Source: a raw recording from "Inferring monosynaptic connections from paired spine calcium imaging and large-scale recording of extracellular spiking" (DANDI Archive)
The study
Neurons from embryonic Wistar rat cortex are grown on high-density microelectrode arrays of 26,400 electrodes. Calcium in dendrites and spines is imaged while about 1,000 electrodes record spiking, to ask whether the neuron driving a given spine can be identified by matching calcium signals to spike trains.

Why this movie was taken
It is one of many such paired recordings, not chosen for what it shows, and may be uneventful. Culture 2282, spontaneous activity; no stimulus or drug is recorded. Spinning-disk confocal, one plane, unnamed fluorescent calcium indicator: cell bodies, dendrites and spines brighten when calcium rises. Left: fluorescence, fixed contrast, gamma 0.6. Right: same field, dF/F against each pixel's 25th percentile in this clip, -4.9% (black) to +119.3% (white), lightly smoothed, dim pixels damped; camera offset was not removed, so change is understated. Acquired at 6.8 frames/s, two frames averaged, so about 0.29 s per frame; 160 frames, 0 to 46.35 s, an excerpt of a longer recording. Resized; scale not recorded; motion and bleaching uncorrected. A faint regular grid would be electrodes. 185 units were sorted from the culture, not necessarily the cells in view.

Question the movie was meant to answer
Which cells and processes change in calcium during spontaneous activity, when, and how do they relate to one another?

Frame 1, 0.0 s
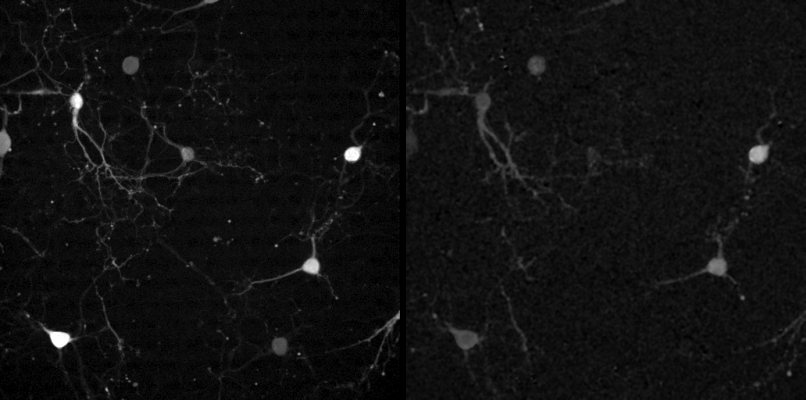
These are rat cortical neurons that have rewired themselves into a network in culture, with somata, branching dendrites and fine, beaded processes visible, some of which may be axons. In such neurons, spikes open voltage-gated calcium channels in the soma and dendrites, while glutamate arriving at a spine admits calcium through NMDA receptors and, locally, voltage-gated channels. Pumps and exchangers then clear it, so an indicator signal outlasts the millisecond spike. Cultures like this often fire in synchronous network bursts, which makes it hard to tell which input drove which spine; pairing calcium imaging with the electrode array is meant to resolve that.

At the start, most neurons in view already hold calcium above their own low level for this clip. The rise is strongest in one compact soma, moderate in the three-process neuron beside it, and weaker in the beaded processes between them, in the lower-left and upper round somata, and in the neuron with the dense dendritic tuft, whose thick dendrites match its soma. The neuron beside that tuft is only slightly raised, and the lower round neuron is at rest. This shared elevation probably is the decaying tail of a recent burst, although a single frame cannot separate decay from onset, and bleaching could exaggerate early values. Bright resting fluorescence in other somata may reflect indicator loading rather than activity.

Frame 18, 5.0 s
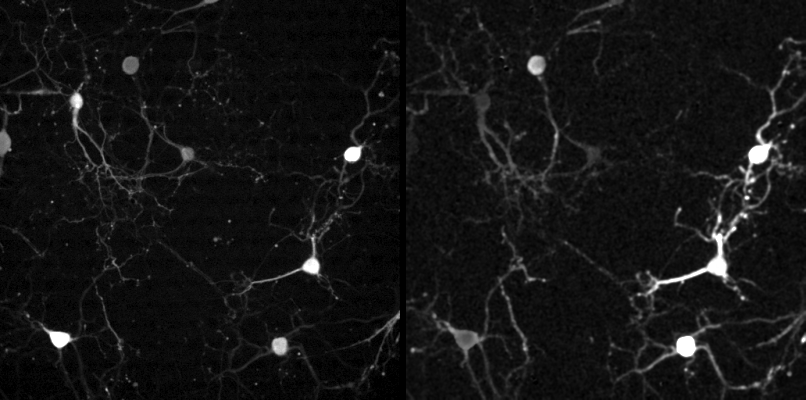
The neurons activate again and again, and different cells join each time. The compact soma's calcium drains over the first second, supporting the earlier reading of a decaying tail, but the lower-left neuron and nearby branches already fire at 0.3 and 1.2 s. At 1.5 s the compact neuron and its three-process neighbour light up together from soma to fine branches, with the upper round neuron and its long dendrite, while the round neuron below the pair stays at rest. Such arbor-wide entry suggests spikes invading the dendrites and opening voltage-gated channels, rather than isolated spine inputs. The dendrites then empty before the somata, probably because thin processes have more membrane, and so more pumps, per volume; diameter is known to affect the size and decay of dendritic calcium (PMC4107854). At 2.3 s the compact neuron's dendrites refill while its neighbour's keep emptying, so the pair is not locked together.

The lower-left neuron and nearby branches fire at 3.8–4.1 s while the pair drains. Then recruitment comes in two steps: at 4.7 s the pair and the lower round neuron fill together, and by 5.0 s the upper round neuron, the lower-left neuron again and, more weakly, the tufted dendrites have joined. This wider recruitment resembles a network burst. The order does not show that one group triggered the other; unseen neurons could drive both.

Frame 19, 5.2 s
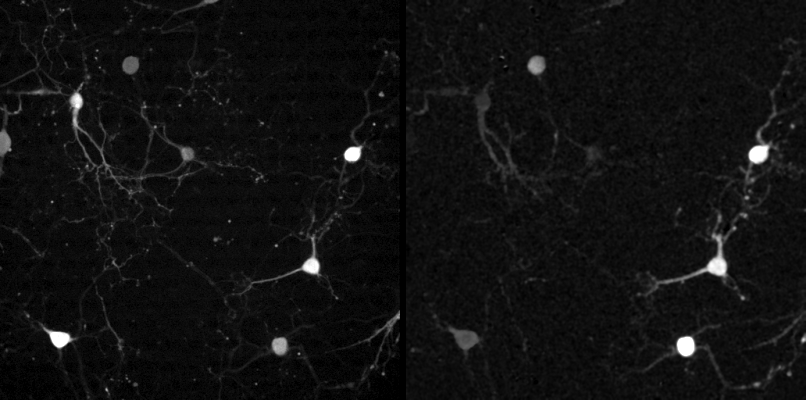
The burst has largely ended, and the neurons are now clearing its calcium: within one frame (about 0.3 s), dendrites of every recruited cell dim together, with no new cell or branch joining. This shared fall suggests that spiking stopped or dropped sharply in the cells in view.

The sharpest split is between dendrites and somata. The three-process neuron's soma keeps about nine-tenths of its calcium rise, but its thick dendrites keep only about two-fifths and its finest branches about a third, so calibre matters more between soma and dendrite than among dendrites. The upper round neuron shows the same split, its soma still elevated while its long dendrite has almost emptied. Somata probably lag because their large cytoplasm, and nucleus, exchange calcium slowly with the membrane pumps. The lower round soma, which took up by far the most calcium (roughly a fourfold signal at 5.0 s), is the exception: it has already lost about a third, so it may clear faster, through smaller size, less buffering or stronger pumping. The compact soma is too bright for its decline to be judged. Several swellings outlast the thin segments joining them, which their larger volume could explain; this alone is not evidence of local synaptic input.

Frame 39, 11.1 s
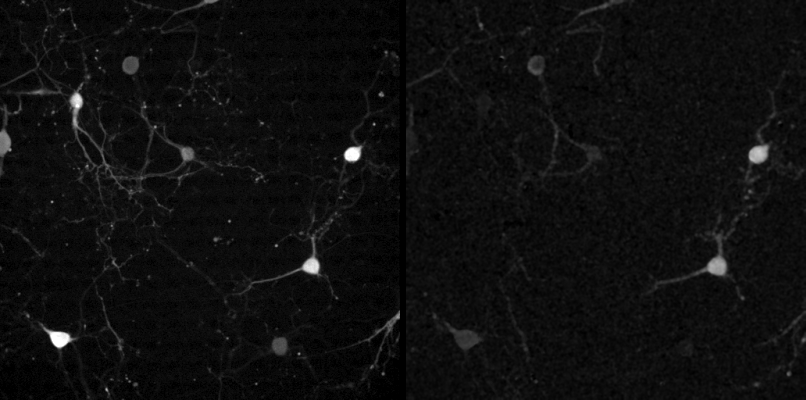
The pair keeps firing together while other neurons join only some of its activations, so the network behaves as loosely coupled subgroups rather than one all-or-none burster. At 6.4 s the compact neuron and its three-process partner refill to their finest branches, with the lower round neuron but without the upper round one. Less than a second later, at 7.3 s, they refill again, now with both round neurons and the upper round cell's long dendrite. At 10.2 s the pair fires once more, as strongly as at 6.4 s, yet the lower round soma stays near baseline. Shared or mutual excitation could lock the pair, while the round neuron probably missed threshold or was inhibited.

At 10.2 s the three-process neuron's dendrites match or outshine its soma, as expected early after spiking; by 11.1 s they have largely emptied while both somata hold residual calcium, slightly more in the compact one.

Other cells keep different timing. At 6.1 s, one frame before the pair's burst, the lower-left neuron's dendrites, a nearby branch and the neuron beside the tuft brighten; the lower-left arbor fills again at 7.9 s as the pair decays, and at 10.2–10.5 s alongside the pair. At 11.1 s the upper round neuron, its dendrite and some top-edge dendrites take up calcium afresh without a pair burst.

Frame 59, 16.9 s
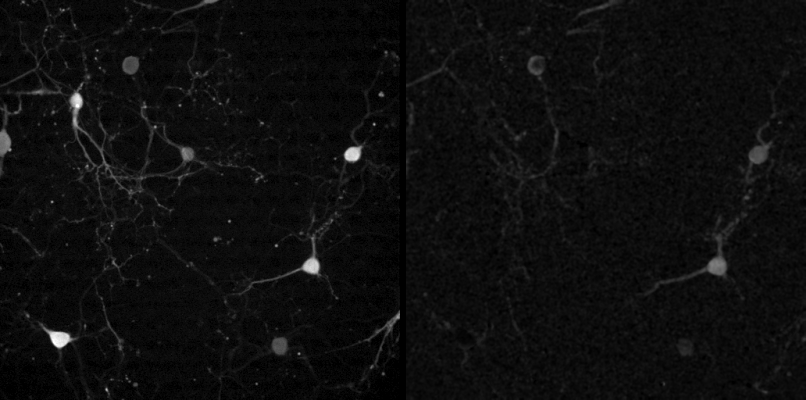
The neurons keep changing partners, and the pair bursts twice more in full. While the pair drains to near baseline by 13.1 s, the upper round neuron and its long dendrite fill at 12.0–12.2 s with at most a trace in the compact cell, and the lower-left arbor fills at 13.1 s. At 13.7 s the pair refills to its finest branches with the lower and upper round neurons, as the lower-left arbor empties. A second round follows: the lower-left arbor at 14.9 s, the upper round neuron with a partial rise in the pair at 15.2 s, then a full pair burst at 15.7 s, as strong as the one at 13.7 s. This time the lower-left arbor fires again in the same frame. So it sometimes precedes the pair by 0.3–0.9 s and sometimes coincides with it. Delayed excitation, rebound or a shared unseen drive could produce this, but these samples do not establish a connection.

The lower round soma joins at 13.7 and 15.7 s, fitting a cell hovering near threshold. The upper round neuron joins the first burst but is fading during the second, so its link to the pair is loose.

At 16.9 s the pair's dendrites and the compact soma rise slightly together with the upper round neuron, a weak fresh activation on top of the decay.

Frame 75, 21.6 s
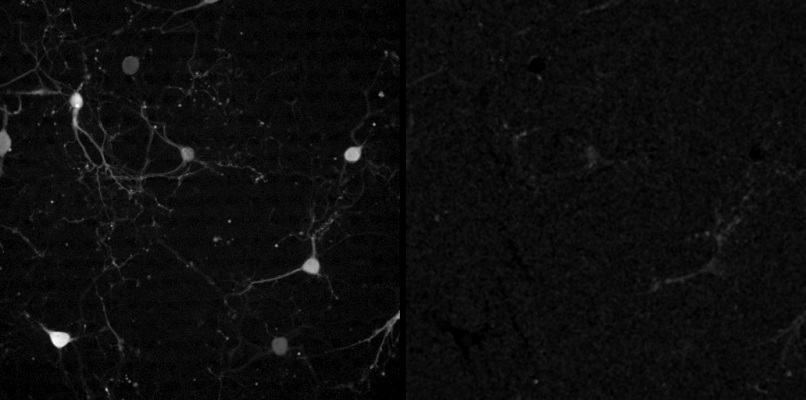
The pair stops bursting, and the other neurons fire in small, shifting groups. At 17.8 s the lower-left arbor fills strongly, but not alone: the upper round neuron with its long dendrite and the compact neuron rise in the same frame, and at 18.1 s the pair follows with a partial refill. At 18.7 s the lower round soma takes up calcium without a pair burst, so it does not simply follow the pair, and at 18.9 s the upper round neuron fills with the neuron beside the tuft. Only at 20.1 s does the lower-left neuron fire essentially by itself. Its dendrites empty within about 0.6 s each time.

At 17.8 s calcium outlines the lower-left soma around a dimmer centre, and by 18.4 s the faint remainder is even. This fits entry at the membrane followed by inward spread. The "nearby branch" I treated separately fills and empties in step with this arbor and appears continuous with it, so it is probably the same cell's dendrite.

At 20.7 s both cells of the pair rise faintly from below their reference level, the compact one too little to look active, and at 21.6 s they begin another faint rise, stronger in the three-process neuron. A few spikes could explain this. By 21.6 s several somata sit below baseline, consistent with deeper rest, though bleaching may contribute.

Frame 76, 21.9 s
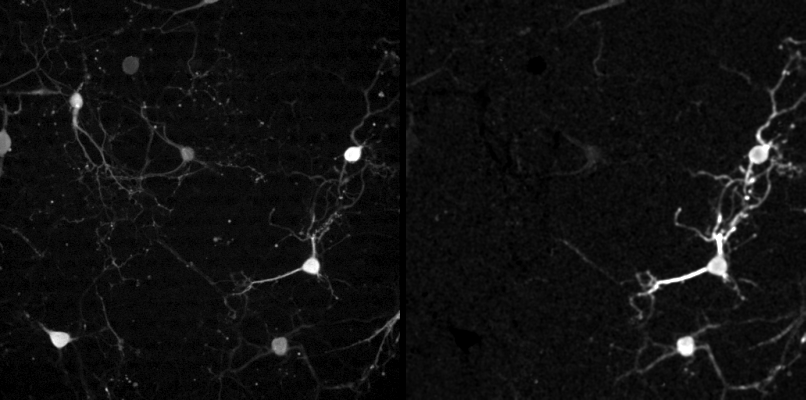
The pair fires together again, abruptly and with the lower round neuron. Within one frame (about 0.3 s) calcium fills the compact neuron and its three-process partner from soma to fine branch tips, most simply explained by spikes invading both arbors and opening voltage-gated channels. The faint signal in the three-process neuron at 21.6 s was a fresh rise, shared more weakly by the compact neuron's dendrites, so it could be the first spikes or input of this burst; it does not show that either cell led.

The frame catches entry early: the three-process neuron's thick dendrites outshine its soma, and the compact soma has a brighter rim than centre, as expected when calcium enters at the membrane. The lower round soma instead outshines its dendrites, possibly because its calcium entry is mainly somatic.

The lower-left and tufted neurons stay below baseline, so this is a subgroup burst. The lower-left neuron's last activation, weak and 0.9 s earlier, had fully cleared, so the pair can evidently fire without the lower-left cell firing just before it. Shared or mutual excitation remains plausible for the pair, whose somata and dendrites rise in the same frame.

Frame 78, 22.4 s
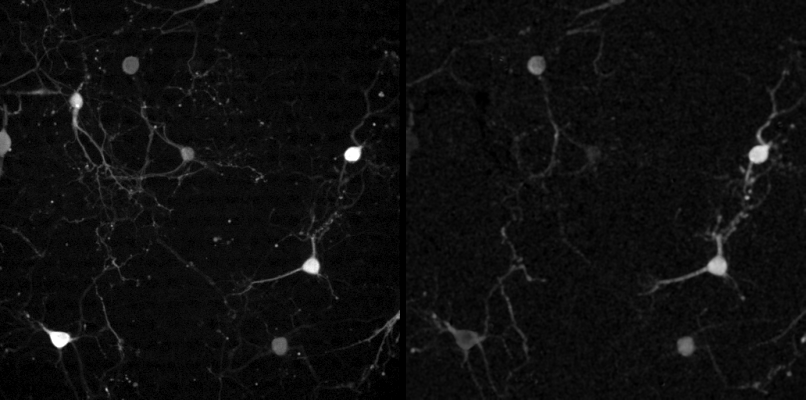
Activity passes from the pair's subgroup to a second one. By 22.2 s the lower-left neuron and the upper round neuron, both below baseline at 21.9 s, take up calcium in soma and dendrites while the pair and lower round neuron are already clearing. Both new somata first show a rim around a dimmer centre, then fill more evenly by 22.4 s, again fitting entry at the membrane followed by inward spread. The upper round neuron's long dendrite also keeps brightening, so its entry probably continued past 22.2 s.

Here the pair leads and the lower-left cell follows, so the two alternate without a fixed leader. Excitation relayed through unseen neurons, or rebound from inhibition, could explain this.

In the pair, fine branches nearly empty and thick dendrites fall below their somata, which become uniform and hold most of their calcium. The lower round soma dims much faster, perhaps because it fired more briefly or buffers calcium less.

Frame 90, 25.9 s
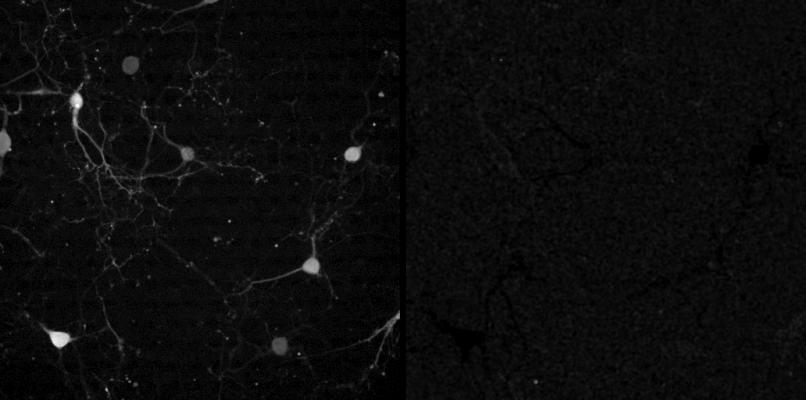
The network fires three more times in different combinations, then falls silent. After most dendrites empty by 23.0 s, the lower-left arbor refills at 23.3–23.6 s while the pair's somata are still clearing. At 23.9 s that arbor has emptied again and the pair and upper round neuron begin to rise instead. At 24.2 s all of them fill together, the lower-left arbor for a second time, with the tufted dendrites. The pair's entry is fresh: its dendrites refill from near baseline and both somata rise above their residual calcium. The burst is much weaker than at 21.9 s, and the lower round soma does not refill, again fitting a cell that misses threshold in some bursts.

The lower-left cell activates first here, whereas the pair led at 21.9 s, strengthening the case against a fixed leader. At 25.1 s the upper round neuron and the neuron beside the tuft rise with only a faint response in the pair, and at 25.4 s the tufted dendrites join as the pair empties; the lower-left cell takes no part. Input shared within this group therefore seems to change from burst to burst.

By 25.9 s nearly all signals are gone. The compact soma and lower-left arbor are below baseline, probably because that reference includes residual calcium from frequent firing; bleaching may contribute.

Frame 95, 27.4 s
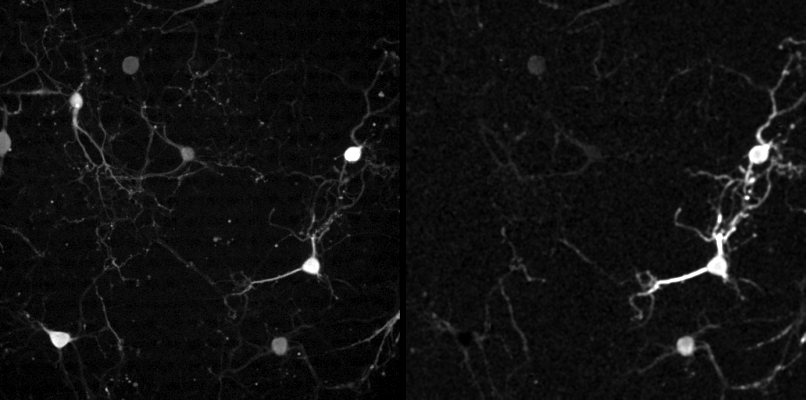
The silence at 25.9 s was only a brief gap: the pair fires weakly, then bursts hard. At 26.2 s the upper round neuron and its long dendrite take up calcium together with a modest rise in the pair, where the compact soma again shows a rim. By 26.8 s most of this has cleared, though the three-process neuron keeps a faint signal after its compact partner returns to baseline.

At 27.1 s calcium rises moderately through both of the pair's arbors, and by 27.4 s it fills them to the finest branches. The two-step rise probably reflects accumulating spikes, although a burst starting late in the 27.1 s frame would look similar. The lower round neuron and its dendrites join only at this stronger stage, consistent with a high firing threshold. The upper round soma rises only faintly this time.

The lower-left neuron's dendrites brighten slightly while its soma stays below baseline, perhaps from synaptic input or very few spikes.

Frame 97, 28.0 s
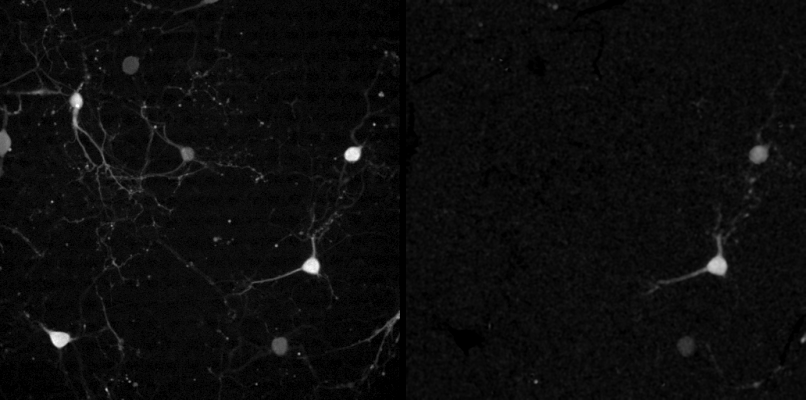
The burst has stopped, and every recruited neuron is clearing calcium with no new cell joining. The pair's finest branches have already dimmed sharply by 27.7 s and are almost empty by 28.0 s, while the three-process neuron's thick dendrites keep an intermediate signal and its soma the most. This again fits clearance set by calibre. A few swellings between the two cells outlast the thin segments around them, as before.

The somata also differ. The lower round soma loses more than half of its signal in the first 0.3 s, as fast a clearance as in its earlier bursts, and the compact soma falls clearly below its three-process partner. The partner also kept calcium longer after the 13.7 and 15.7 s bursts and at 26.8 s, but the compact soma held slightly more after the 10.2 s burst. The difference within the pair therefore probably depends on how long or hard each cell fired, rather than only on fixed size, buffering or pumping.

The lower-left neuron's faint dendritic rise is nearly gone by 27.7 s without its soma ever filling, so it was brief and led to no visible burst. The upper round soma and some top-edge dendrites sink below baseline, again marking deeper rest.

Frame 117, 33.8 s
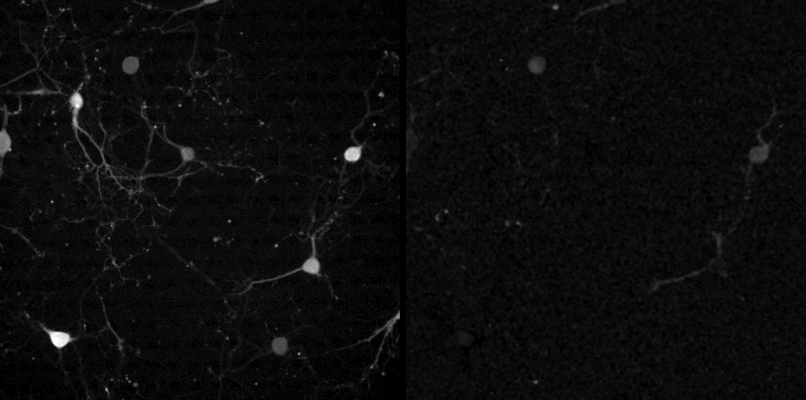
The pair and the lower round neuron drop out of strong bursting, while the lower-left and upper round neurons keep firing about as before. At 28.3–28.6 s the upper round neuron and its long dendrite fill strongly, with a modest refill in the pair, and the lower-left arbor follows at 28.6 s. The upper round neuron and the pair rise weakly again at 29.4 s. The neuron beside the tuft holds a modest signal at 30.0 s, the lower-left arbor fills strongly at 30.3 s, and weaker activations of the pair and upper round neuron follow at 30.6 and 31.5 s. The array's population peaks keep the same size and rate, so the culture as a whole has not gone quiet.

From 30.6 to 32.6 s, two small spots on the three-process neuron's long dendrite stand above the segments beside them. They first show during or just before weak entry along the whole dendrite at 30.3–30.6 s, which repeats at 31.2–31.5 s, and they outlast it, so slowly emptying swellings explain them at least as well as local synaptic entry. A short stretch of fine branch toward the compact neuron also stays raised at 32.9 s, when the rest of the arbor is below baseline; it may be a crossing axon.

At 33.2 s the lower-left arbor fills, and at 33.5 s the upper round neuron fills strongly with a weak rise in the pair. The three-process soma rises in the same frame as its dendrites, from below its reference, so this looks like a few spikes rather than dendritic input alone. By 33.8 s these signals are fading, and the lower round neuron stays silent.

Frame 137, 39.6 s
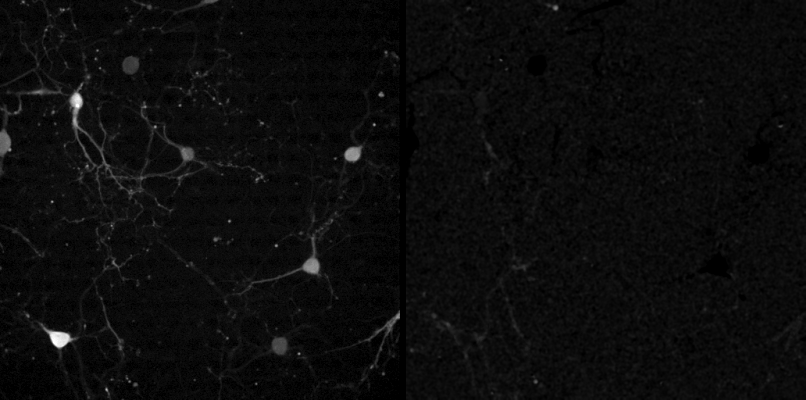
The pair comes apart while the other neurons keep firing in mixed groups. At 34.4 s the lower-left arbor fills strongly, the upper round neuron rises, and the compact neuron begins to take up calcium; by 34.7 s the compact neuron is well filled while its three-process partner, soma and dendrites, keeps falling. Beaded processes running toward the partner light up too, so they probably belong to the compact cell. If they contact the partner, this activity was not enough to fire it, which favours shared input over tight one-way drive.

The lower-left arbor fires weakly at 36.1 s, followed by the upper round soma and tufted dendrites at 36.4 s. After near silence at 36.7 s, the lower-left arbor and tufted dendrites rise at 37.3 s, and at 37.6 s the upper round and compact neurons and, weakly, the three-process neuron join; the lower round neuron stays silent. A rim on the compact soma again indicates recent entry.

At 38.5 s the lower-left and upper round neurons fire once more, and at 38.8 s the three-process neuron rises without its compact partner, the converse of 34.7 s. Its soma looks dark only because it starts well below its reference level; it rises together with the dendrites, so this is better explained by a few spikes than by input confined to dendrites. By 39.1–39.4 s most cells are at rest, and at 39.6 s the lower-left arbor begins to rise again.

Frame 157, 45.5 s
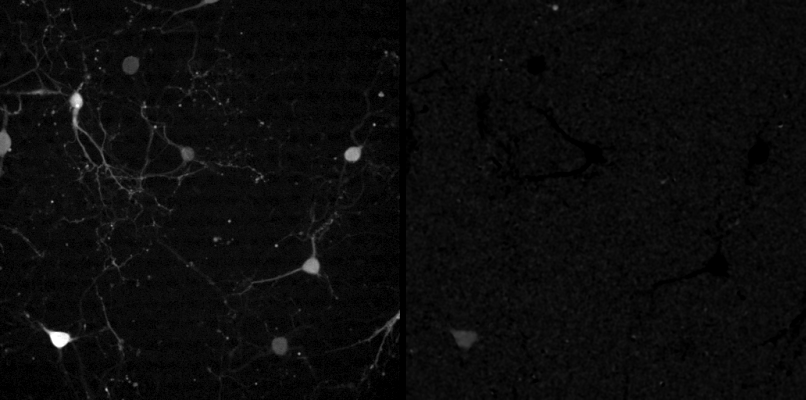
Neurons keep activating in small, changing groups, and the pair never bursts strongly. The broadest activation comes first: at 39.9 s the upper round neuron and its long dendrite, the compact neuron with a rimmed soma, the three-process neuron and, weakly, the tufted dendrites fill together, as the array records its largest population peak of the clip. By 40.5 s only a faint remainder is left in the three-process neuron's dendrites.

The lower-left neuron then fires at 41.1 s, with the upper round neuron following at 41.4 s, and at 41.7 s the tufted dendrites carry the main signal although the neuron beside them stays at deep rest, so neighbouring arbors need not share effective drive. The lower-left arbor fires alone at 42.0–42.3 s and is joined at 42.6 s by the upper round neuron and, faintly, the pair's dendrites. At 43.7 s the upper round neuron fills more strongly, with weak rises in the pair.

In these weak activations the three-process soma still rises with its dendrites, by roughly the same proportion as in strong bursts, but from below its reference level, so it appears dim. This fits a few spikes filling the whole cell better than isolated dendritic input.

At 44.9 s the lower-left arbor fires strongly, with faint rises in the compact and three-process dendrites, and by 45.5 s its soma alone holds even, moderate calcium above emptied dendrites. Deep rest elsewhere mostly reflects reduced firing, because the lower round soma, imaged for as long, has barely dimmed.

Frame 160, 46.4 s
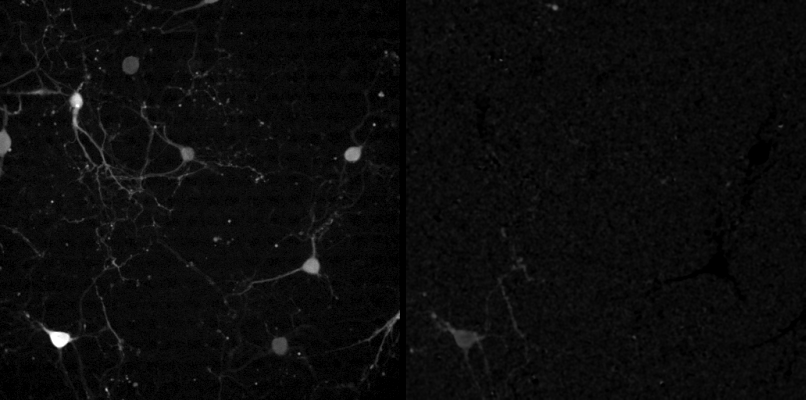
The network ends the excerpt with one more weak activation that reaches different neurons in turn. At 45.8 s calcium enters the upper round neuron, as a somatic rim with its long dendrite, and rises faintly in fine branches around the tuft, top-edge dendrites and the three-process neuron, whose dendrites show it best because its soma starts from below its reference level. The lower-left soma is still fading, so this cell does not lead.

By 46.1 s the lower-left soma refills with its dendrites and the long branch beside it, while the three-process neuron is already emptying. That branch again changes with the arbor, supporting the idea that it is the same cell's dendrite. The neuron beside the tuft climbs from deep rest, soma and dendrites together, to about baseline by 46.1–46.4 s, probably through a few spikes.

At 46.4 s only the lower-left cell clearly holds calcium. The compact and lower round neurons never joined this activation. The roughly 0.3 s delay could reflect relayed excitation or a shared unseen drive; calcium alone cannot establish a connection.

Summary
These cultured cortical neurons work as overlapping groups whose membership changes from one activation to the next, roughly once a second. When a neuron activates strongly, calcium fills its soma and branches within about 0.3 s, most simply through spikes opening voltage-gated channels. Dendrites then lose more than half of their rise within one frame, the finest slightly faster than the thick ones, while the three-process soma keeps about nine-tenths; thin processes have more membrane per volume, which is known to affect dendritic calcium (PMC4107854). The lower round soma is an exception that clears faster. Calcium left at 0 s probably decayed from an earlier burst. Until 28 s the compact neuron and its three-process partner burst together repeatedly (1.5, 4.7, 6.4, 7.3, 10.2, 13.7, 15.7, 21.9 and 27.4 s, more weakly at 24.2 s). The lower round neuron joined six of these bursts (4.7, 6.4, 7.3, 13.7, 15.7 and 27.4 s strongly) as well as 21.9 s, and fired once without them (18.7 s). After 28 s the pair's activations became weak and the lower round neuron fell silent, but the lower-left and upper round neurons kept firing, and the array's population peaks kept their size and rate. The pair separated at 34.7 and 38.8 s, and by 46.4 s only the lower-left neuron clearly held calcium.

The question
The movie answers this partly. It shows clearly which somata and arbors change and roughly when: the pair's shared bursts, the two-step recruitment at 4.7–5.0 s, the handover to the lower-left and upper round neurons (22.2–22.4 s), and the final lower-left activation (46.1–46.4 s). The pair rises in the same frame in every strong burst but is not obligatorily coupled (2.3, 34.7, 38.8 s). The lower-left cell sometimes precedes the pair by 0.3–0.9 s, sometimes coincides and sometimes follows; over the whole clip it has no consistent lag to the pair or to the upper round neuron. The upper round neuron and tufted dendrites weakly follow the array's population peaks, whereas the pair and the lower-left cell show no clear relation to them. Sampling every 0.29 s cannot resolve synaptic order, and unseen neurons may drive several cells. No spine input is convincingly isolated, and without matched spike trains no connection can be assigned.

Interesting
First, the pair's coupling depends on how strongly it fires: near-perfect in strong bursts, looser in weak activations early and late, although weak signals are also noisier. This, with the separations, favours shared input over a strong one-way synapse. I am moderately sure of the pattern but unsure of its cause. Paired patch recording, or stimulating each cell in turn, would test it.

Second, the pair and lower round neuron left the bursting population while culture-wide firing continued. Inhibition, synaptic depression or a change in which routes the bursts take could do this; focus and bleaching are unlikely, since position is stable and the lower round soma's resting signal barely fell. Confidence in the cause is low; following the cells for longer, and blocking GABA-A receptors, would help. The three-process neuron's apparent dendrite-only rises in this period (33.5, 38.8, 42.6, 45.8 s) include its soma, which starts below the reference level, so they suggest a few spikes rather than isolated synaptic input.

Third, several somata brighten at the rim before filling evenly (12.0–12.2, 22.2–22.4 s). This suggests entry at the membrane and inward spread, perhaps into the nucleus, which could matter for activity-dependent transcription; in hippocampal neurons the nuclear envelope itself did not measurably delay calcium (PMC1950097), so distance from the membrane may set the lag. I am moderately sure, although the uncorrected camera offset understates change in a dim centre. A nucleus-targeted indicator would test it.

